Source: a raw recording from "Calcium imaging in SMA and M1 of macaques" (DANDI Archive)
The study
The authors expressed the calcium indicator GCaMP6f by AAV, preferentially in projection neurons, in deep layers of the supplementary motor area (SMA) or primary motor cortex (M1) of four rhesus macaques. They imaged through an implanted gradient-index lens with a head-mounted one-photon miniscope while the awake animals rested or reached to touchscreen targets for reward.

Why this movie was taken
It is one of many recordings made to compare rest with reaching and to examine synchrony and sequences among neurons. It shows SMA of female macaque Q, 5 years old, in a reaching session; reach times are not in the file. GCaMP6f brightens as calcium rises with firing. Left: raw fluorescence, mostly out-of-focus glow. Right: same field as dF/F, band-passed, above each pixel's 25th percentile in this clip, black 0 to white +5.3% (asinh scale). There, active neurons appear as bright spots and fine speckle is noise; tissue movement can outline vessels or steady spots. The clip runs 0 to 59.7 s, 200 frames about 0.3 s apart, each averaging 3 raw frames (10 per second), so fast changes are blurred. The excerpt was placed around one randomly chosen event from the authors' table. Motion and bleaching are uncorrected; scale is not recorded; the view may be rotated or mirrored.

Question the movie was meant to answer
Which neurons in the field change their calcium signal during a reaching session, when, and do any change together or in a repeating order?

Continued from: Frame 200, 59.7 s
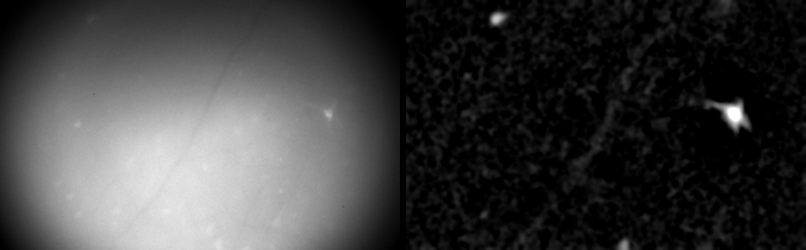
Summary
Deep-layer projection neurons in SMA admit calcium when they spike, and GCaMP6f reports it as a smoothed, slowly decaying signal. Over this minute, firing was sparse and passed between small subsets of cells, several of which fired more than once. A first wave built from 0 to 5.4 s on both sides of the vessel and faded from then on. Further clusters of onsets came at 10.5–11.4 s, 14.4–15.6 s and 31.5–32.4 s, with quieter periods between. Within each cluster, some neurons cleared calcium in a few seconds, as after a single burst, while others stayed high for many seconds, so firing probably continued. One vessel-side soma switched on at about 3.6 s, peaked near 14 s and then ebbed gradually, nearing the noise by about 44 s. From 46.8 s a pyramidal far-side neuron, the late joiner of the first wave, fired again, and a dendrite-bearing neighbour took over from about 55.8 s. The edge neuron was active in three periods (from 0, 31.8 and 47.7 s) and the first wave's second neuron in four (from 0.9, 14.7, 37.8 and 54.6 s). A straight process at 45.0–46.8 s was probably an apical dendrite. Faint bands along the main vessel and a short far-side bar on a capillary most likely reflect movement or blood.

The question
The movie answers this partly. Which neurons change, and when, is clear for the brighter somata: the edge neuron (0.0, 32.7 and 59.7 s), the second neuron (2.1 and 16.5 s), the vessel-side soma (11.4 and 30.3 s), the pyramidal cell (5.4 and 48.9 s) and the dendrite-bearing neuron (59.7 s). Some cells change together, rising within about a second of each other, as in the group present at 11.4 s. The best repeated pairing is the edge neuron with a small far-side source: both were raised at 0.0 s, both rose at 31.8 s and both rose again at about 53.4 s. Shared input is plausible, but so few coincidences do not exclude chance. No order clearly repeated: the pyramidal cell came after the edge neuron in the first wave and before it at 46.8–47.7 s, and the second neuron fired at 14.7 s without the edge neuron. A neuron beside the vessel burst at 0.3, 11.1 and 20.7 s, about 10 s apart, and then stopped. Without reach times, no event can be tied to movement. Sampling at 0.3 s cannot separate a synchronous volley from a fast sequence. Tissue shifts were small, but weak and diffuse signals remain uncertain.

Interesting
1. The vessel-side soma kept high calcium for more than half a minute while other cells came and went. It may carry a persistent state, such as readiness or posture. It started and ended near the noise in dF/F, which argues against a permanently calcium-loaded, unhealthy cell, though strong indicator expression could still slow its decay. I am fairly sure of the elevation and unsure of its cause. Follow it across sessions, with motion correction, reach times and electrophysiology.

2. The edge neuron fired in three periods, and a small far-side source was active near the start of the first two and during the third. This could be recurring input around task events or coincidence. I am confident that each recurrence comes from the same place, but not of the link or its meaning. Align both cells to many reaches and compare with rest.

3. A straight, two-stranded process lit up at 45.0–46.8 s from the field edge, rising within about half a second and fading over about a second. It follows no dark vessel, and other recordings from this animal show similar processes joined to firing somata, so an apical dendrite is likely; in mouse layer 5, apical and somatic signals are tightly coupled (PMC6974354). Its soma lies out of view, so I am only moderately confident. Moving the field, or fast two-photon imaging of sparsely labelled cells, could trace it to its soma.

